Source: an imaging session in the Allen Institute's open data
# A thin, fast band of cells in the visual cortex of a mouse that brakes before it licks

About 200 µm below the surface of this mouse's primary visual cortex lies a band of neurons that answers a picture 20 to 30 ms sooner than the cells above and below it. A third of the cells at its core also burst when a picture disappears. Less than 40 µm deeper, both properties are much rarer. The slower cells nearer the surface are better at marking a picture as different from the last one.

The mouse adds a second story. It ran almost without pause and braked hard whenever it was about to lick. The braking indicates that it had noticed most of the changes it was scored as missing. When it stopped for a change, the cortex's response to the next flash was roughly halved, an effect that could easily be mistaken for adaptation.

## The circuit and the experiment

Primary visual cortex (V1) receives signals from the eye through the thalamus. In the textbook circuit they arrive mainly in layer 4, pass up to layers 2 and 3, and then down to layer 5. Inhibitory neurons and inputs that report movement and arousal adjust each stage.

Here 3,466 neurons were followed for 75 minutes in a column 400 µm wide, at eight depths from 45 to 318 µm. The mouse, a female nearly seven months old, made the fast calcium indicator jGCaMP8s in excitatory and inhibitory neurons alike, tethered to the cell body. The two classes cannot be told apart here. Activity is given as the percentage change in a cell's fluorescence.

The mouse was at a late stage of training in change detection. One of eight natural pictures flashed for 250 ms every 750 ms, with grey in between. Licking 150 to 750 ms after a switch to a different picture earned water. About 4% of flashes were omitted. Five minutes of grey screen came before and after the hour-long task, and a short repeated film ended the session. The mouse caught 181 of 240 changes and licked falsely at 8% of ordinary repeats. It ran for 92% of the task, and its median speed was 47 cm/s.

The basic picture code was as expected. Of all cells, 77% responded to at least one picture, typically to two of the eight. The population identified the picture on 99.9% of single flashes.

## One band answers first and marks the picture's end

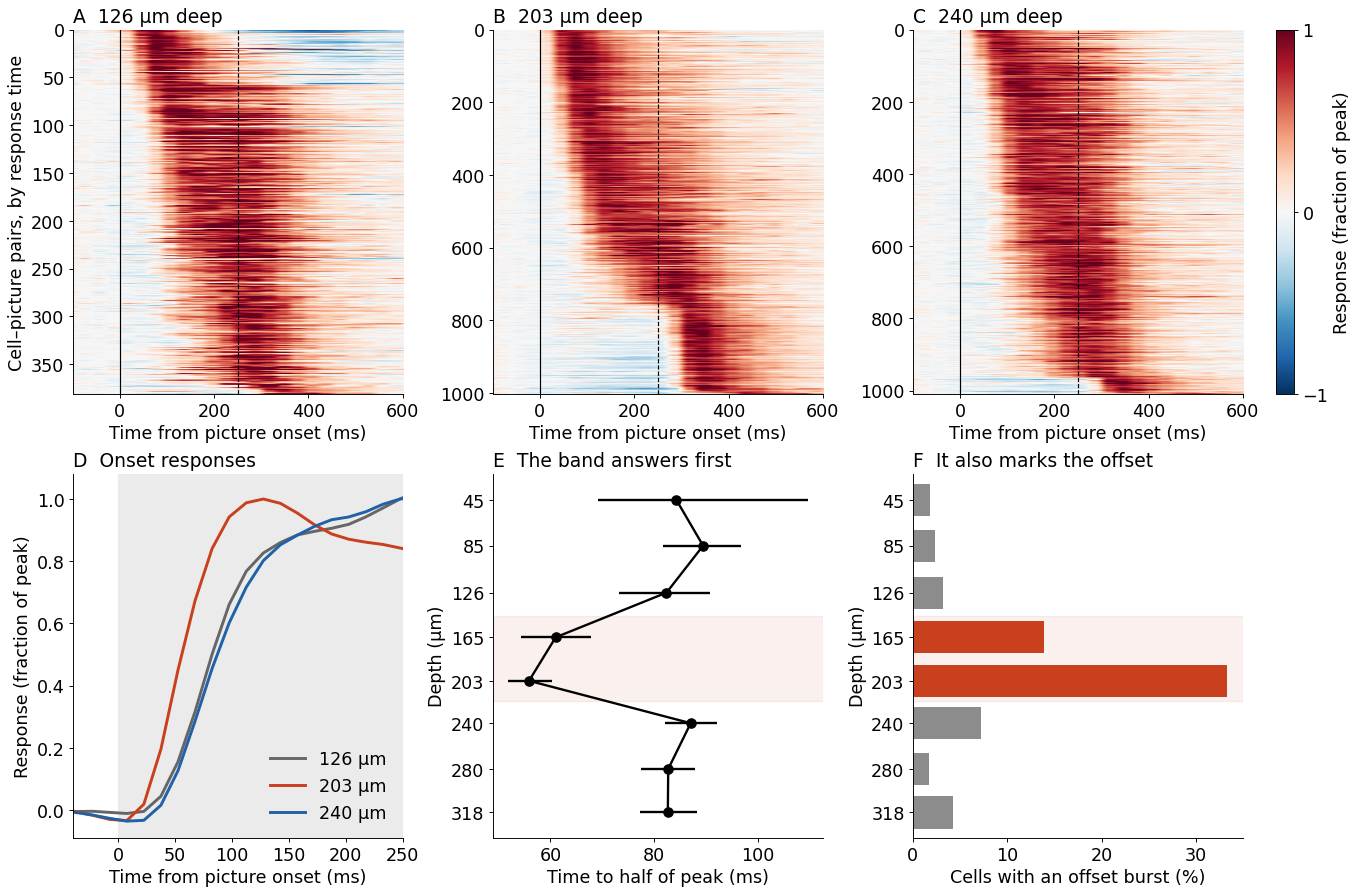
*A–C: each row is one cell's response to one picture, ordered using separate trials. The picture is on between the solid and dashed lines. D–F: response speed and offset bursts by depth, with 95% intervals in E.*

**Cells at 165 and 203 µm lead the column.** Their average responses reached half of their peak 61 and 56 ms after a picture appeared. At each of the other six depths this took 82 to 89 ms. The lower border was abrupt: cells at 240 µm needed 87 ms. Every depth held a mixture, but about half of the strong responses at 203 µm were fast, against fewer than a fifth at 240 µm. The shapes differed too. The average response at 203 µm peaked near 130 ms and then sagged, while responses at 126 and 240 µm kept climbing for as long as the picture stayed on.

Cells at 203 µm led those at 240 µm for all eight pictures, for changes as well as repeats, and at low and high running speeds. The lead is not an artefact of scanning the depths in turn. A trace of stray light from the screen stamped each flash on every plane, and those stamps agreed to within 1 ms.

**The same band signals that a picture has gone.** At 203 µm, 180 of 541 cells (33%) gave a sharp burst at the end of at least one picture. The share was 14% at 165 µm, 7% at 240 µm and 2–4% everywhere else. The burst reached half height 46 ms after the picture vanished, and it was absent when the flash had been omitted. The excess at 203 µm appeared in all four quarters of the field and in cells with weak or strong signals. It survived full subtraction of the glow from surrounding tissue.

These cells were not general detectors of an ending. About half burst after only one of the eight pictures. Most (89%) also responded to the *onset* of some other picture. They seldom responded to the onset of the picture whose end excited them, although a lingering onset response can hide a burst.

Other work offers a simple mechanism. Many cells that receive thalamic input have adjoining zones in their receptive fields that prefer light and dark. A picture with the right arrangement excites such a cell on arrival. A picture with the opposite arrangement excites it on removal, because the return to grey is then a step in the preferred direction. The stray light dipped during all eight pictures, so an overall brightening at their end may also contribute. Short latencies and this kind of sign reversal both suggest direct thalamic drive.

My guess is that the band is the top of layer 4, or its border with layer 3. Its nominal depth is shallow for that, but the anatomy is compatible. Cell bodies were about 10 µm across at 203 and 240 µm, slightly smaller than those above, and grew to 13 µm at 318 µm, as expected on entering layer 5. The surprise is the population at 240 µm. Its cells were equally small and the most often responsive of all (92%), yet they were slow. If both depths belong to layer 4, that layer holds two functional tiers. The distinction may be specific to abrupt flashes. During the film, fluctuations faster than 1 Hz made up similar shares of the repeatable response at the two depths, 16% and 14%.

## The change signal grows towards the surface and survives the mouse's errors

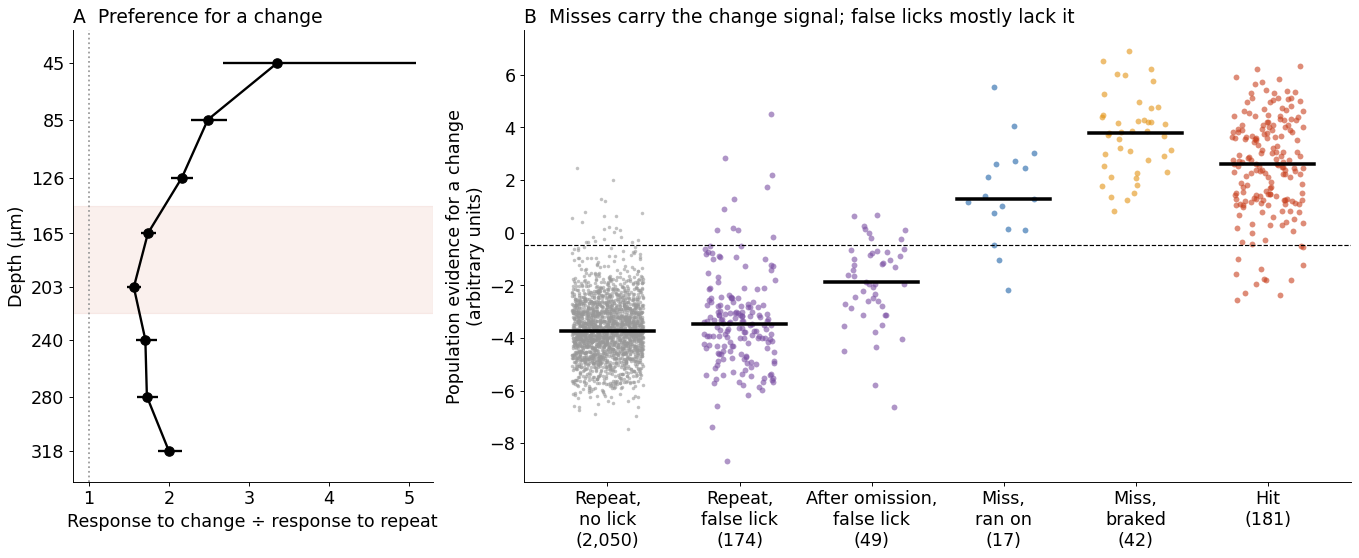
*A: preference for a changed picture at each depth, with the fast band shaded. B: each dot is one flash, scored by a weighted sum of all cells that was fitted on other parts of the session. Bars are medians. The dashed line lies midway between typical repeats and typical changes.*

**Cells near the surface favour a change most.** Overall, a picture evoked 1.9 times as much activity when it had just replaced another as when it was being repeated. The ratio was 1.6 at 203 µm. It rose steadily towards the surface, to 2.2 at 126 µm, 2.5 at 85 µm and 3.4 among the sparse cells at 45 µm. Superficial cells achieved their high ratio mostly by responding little to repeats.

Below the band the ratio stayed low, at 1.7, and reached 2.0 only at 318 µm. Among cells clearly driven by the picture it was about 1.5 at both 203 and 240 µm. The sharp border in response speed is therefore not a border in the preference for change.

Adaptation is the established candidate for this signal. A network with synapses that weaken with use reproduces both the neural responses and the errors of mice in this task (Hu and colleagues, 2021). If each synaptic stage adds some adaptation, the preference for change should grow on the way from the middle layers to the upper ones, as it did here. Local inhibition or feedback from other areas could produce the same gradient.

**The cortex registered the changes that the mouse missed.** Activity within the first 150 ms separated changes from repeats with a score of 0.99, where 0.5 is chance and 1 is perfect. Over the full flash, the population signalled a change on 57 of 59 misses and 168 of 181 hits, against 1% of repeats that drew no lick.

The legs explain most of these misses. On hits, the mouse had halved its speed by about 0.23 s and first licked at 0.45 s. It also braked on 42 of the 59 misses, compared with 4% of repeats without a lick. On 32 of those 42 it licked within a second, just too late for water. These were failures of timing.

Only on 17 misses did the mouse run straight on. Fifteen were changes to just two of the pictures, and the cortical change signal was weaker, though usually present. Weak drive is not the whole explanation, because three other pictures evoked equally small average responses and the mouse never ran through them.

False licks were a different kind of error. The population signalled a change on only 10 of 174. The mouse was already slowing before the flash appeared, running at 37 cm/s compared with 62 cm/s before other repeats. Cortical activity just before the flash did predict a false lick, with a score of 0.75. But running and recent task history predicted it better, at 0.84, and the neurons added nothing to them. Most false licks therefore look like guesses prepared in advance, with V1 reflecting the preparation.

## Stopping weakens the next response, and sprinting quiets the background

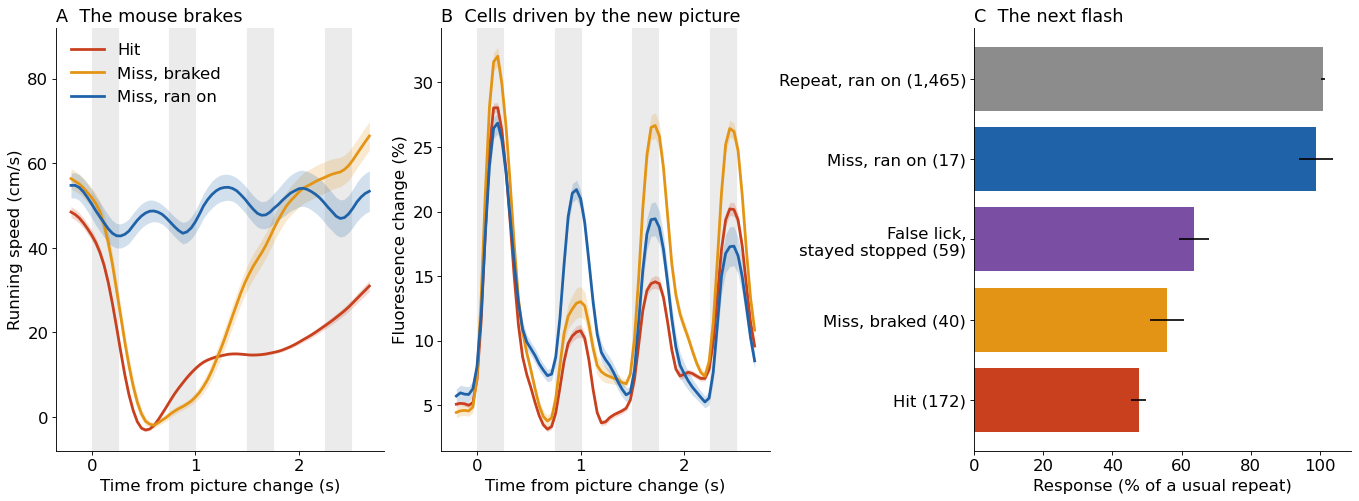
*A, B: running and neural activity after a change. Grey bars are flashes and shading is the standard error. C: the response to the flash that follows each kind of event, with numbers of trials.*

**After a stop for a change, cells respond at about half strength.** Cells driven by a new picture gave 147% of their usual response to its first flash. The second flash drew only 53%, and the next three drew 78%, 90% and 96%. This looks like deep adaptation followed by recovery. The errors suggest otherwise.

On the 17 changes that the mouse ran through, the second flash drew 99% of the usual response. Adaptation had reached its steady level in a single flash, with no undershoot. When the mouse braked, the second flash drew 48% on hits and 56% on misses. The contrast held for the two pictures that it tended to run through, at 99% against 42%. After a braked miss the mouse soon sped away, and the third flash rebounded to about 120%.

Neither water nor licking was required, since the eight braked misses with no lick gave 60%. Nor was a change required. On the third of false licks after which the mouse stayed stopped, an unchanged picture drew 64%. If it was already running again when the flash came, there was no loss. Low speed explains only part of the drop on hits, however, because hits at the same low speed fell further, to 40%.

The loss was greatest in the slow cells at 240 µm, which kept 34% of their response after a hit. A blink or a shift of focus is an unlikely cause. Offset bursts to that same flash kept 89% of their size, the picture could still be identified on 94% of trials, and the brightness of the quietest cells moved by only 1–2% on average.

Locomotion is known to strengthen V1 responses and to make them more sustained (Horrocks and colleagues, 2024). Here that support seems to be withdrawn within a second of braking. A fall in cholinergic or other movement-related input is a plausible cause, though none was measured. In a mouse with this habit, an average over repeats mixes sensory adaptation with the consequences of the animal's own response.

**Once the mouse is moving, more speed means less background activity but larger responses.** With no licking and the same pictures on the screen, average activity at 203 µm was 28% lower above 60 cm/s than at 10–40 cm/s. It was only about 3% lower at 240 and 280 µm, and 14–19% lower at the other depths. Single cells showed the same border. Those strongly opposed to speed, with a correlation below −0.25, made up 9% of the population at 203 µm and under 2% at 240 µm. The mouse tended to sprint soon after licking and to slow as a change became likely, but allowing for this barely altered the pattern.

The loss fell mainly between pictures. Across the column, activity just before a flash was 22% lower in a sprint. The rise that a picture evoked from that lower level, in the cells it drove, was 22% *larger*. This gain was 12% at 203 µm and 40% at 240 µm, the depth that also lost most from a stop.

The decline did not need pictures. On the grey screen, sprinting lowered activity at 85–203 µm by 23–41% and left cells at 280 µm unchanged. Each grey period held only about 40 s of slow running, however, and the border between 203 and 240 µm appeared in only one of the two.

V1 is known to contain cells that rise with speed, fall with it, or prefer intermediate speeds, with a positive balance overall (Christensen and Pillow, 2022). In this unusually fast mouse, pictures stood out more against the background as speed rose. One possibility is that running raises visual gain while also recruiting inhibition that holds down background firing. Another is that the mouse's alertness changed as it slowed. Without a record of the pupil, these cannot be separated.

## Ramping cells carry a trace of the last picture

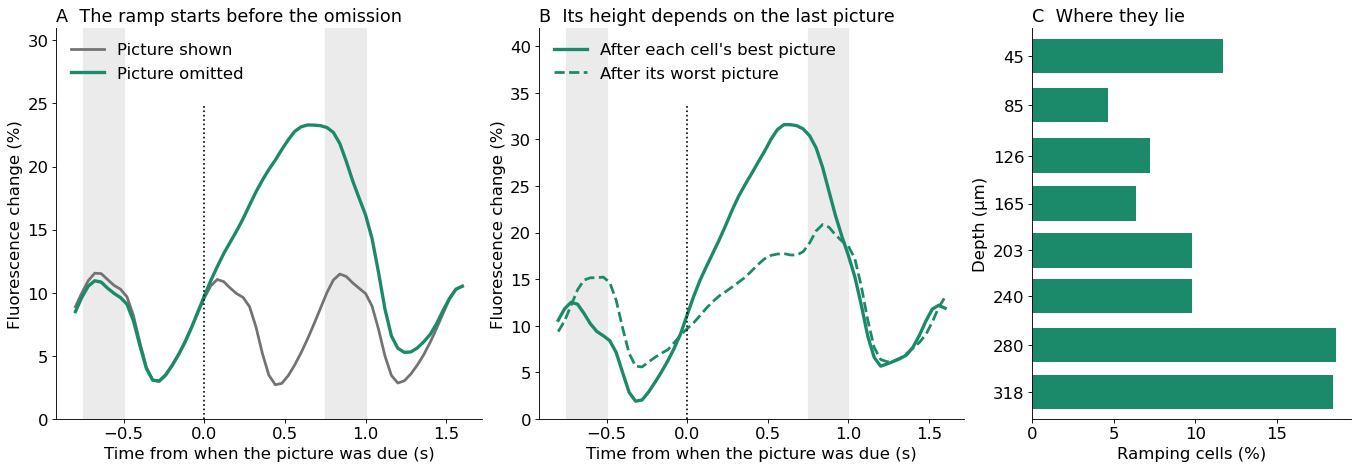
*A, B: ramping cells, chosen on half of the omissions and shown on the other half. Grey bars are the flashes before and after the omitted one. C: their share of the cells at each depth.*

**One cell in ten climbs through an omitted flash.** These 348 cells were most common at 280 and 318 µm, where they made up 19% of the population, against 6% at 85–165 µm. Their average rise began about 0.2 s after each picture ended, in ordinary gaps too, and the next picture normally cut it short. When that picture failed to come, fluorescence continued from 10% to 23% and levelled off about 0.6 s later. Nothing new happened at the moment the picture was due.

This agrees with electrical recordings in the same task, in which visual cortical neurons ramp through omissions without a time-locked response (Nitzan and Buzsáki, 2025). Inhibitory cells that express the peptide VIP also ramp between familiar pictures (Garrett and colleagues, 2020). The abundance of ramping cells in the deepest planes suggests that many here are of other types.

The ramp depended on what had been shown. On independent trials, a cell rose by 25 percentage points after its best picture and by 10 after its worst. Lingering indicator glow cannot explain this, because the cells were slightly *less* active during the picture that later sent them highest. A rebound from picture-specific inhibition would produce such a trace, and so might an afterimage arriving from the retina.

More than a second after the last picture had vanished, the population still identified it on 86% of omissions, where guessing gives about 15%. The other cells did just as well without the ramping cells, so the trace was widespread, and in some cells it may be fading glow. Since the expected picture was always the previous one, memory and prediction cannot be distinguished.

The mouse rarely licked during an omission (4%), but it licked at 48% of the flashes that followed one. Those flashes evoked 1.3 times the usual response, consistent with partial recovery from adaptation. The 49 that drew a lick moved the population only a quarter to a third of the way towards its change signal, and just 8 passed the midpoint. Ramp height barely predicted the lick (score 0.58). The broken rhythm seems to have prompted licking without a full imitation of a change in this patch of V1.

## On a grey screen, cells keep their partners

**Spontaneous activity resembles the variability of visual responses more than the responses themselves.** With running and the column-wide average set aside, the pattern of which cells fluctuated together was partly preserved between the two grey periods an hour apart, with a correlation of 0.29. It matched the pattern of shared flash-to-flash variability in the task nearly as well, at 0.21 before the task and 0.25 after. It matched the similarity of the cells' picture preferences far less, at 0.04 and 0.07. Eight pictures measure preference coarsely, and responses to the film matched somewhat better, at 0.08 and 0.10.

The activity patterns that distinguish the eight pictures held 0.7% of spontaneous variance before the task and 0.9% afterwards. That is three to five times chance, but it is a small share, and most of it was there before the day's first picture. It gives little support to replay.

The groups described above remained faintly visible. Offset cells at 203 µm were more correlated with one another than with other cells at that depth, 0.010 against 0.004. Stable wiring or shared inputs probably hold such groups together, whether or not there is anything to see.

Ramping cells were about 2.5 times as active as other cells on the first grey screen. After the task their activity was 46% higher still, against 20% for the rest, at a similar running speed. Even so, they averaged only 7% and 11% in the two grey periods, well below the 23% they reached in an omission. They favour a blank screen, but their ramp is an overshoot and more than a return to rest.

## How far this reaches

All the measurements come from one column in one mouse on one day. The layer names are inferred, and the mechanisms are proposals that were not tested by intervention. Eye position and pupil size were unavailable, so small eye movements and arousal may contribute to the effects of running and braking. The best-supported result is the depth profile: within a few tens of micrometres, this cortex passes from a population rich in cells that promptly report a picture's arrival and removal to one that builds its response more slowly.

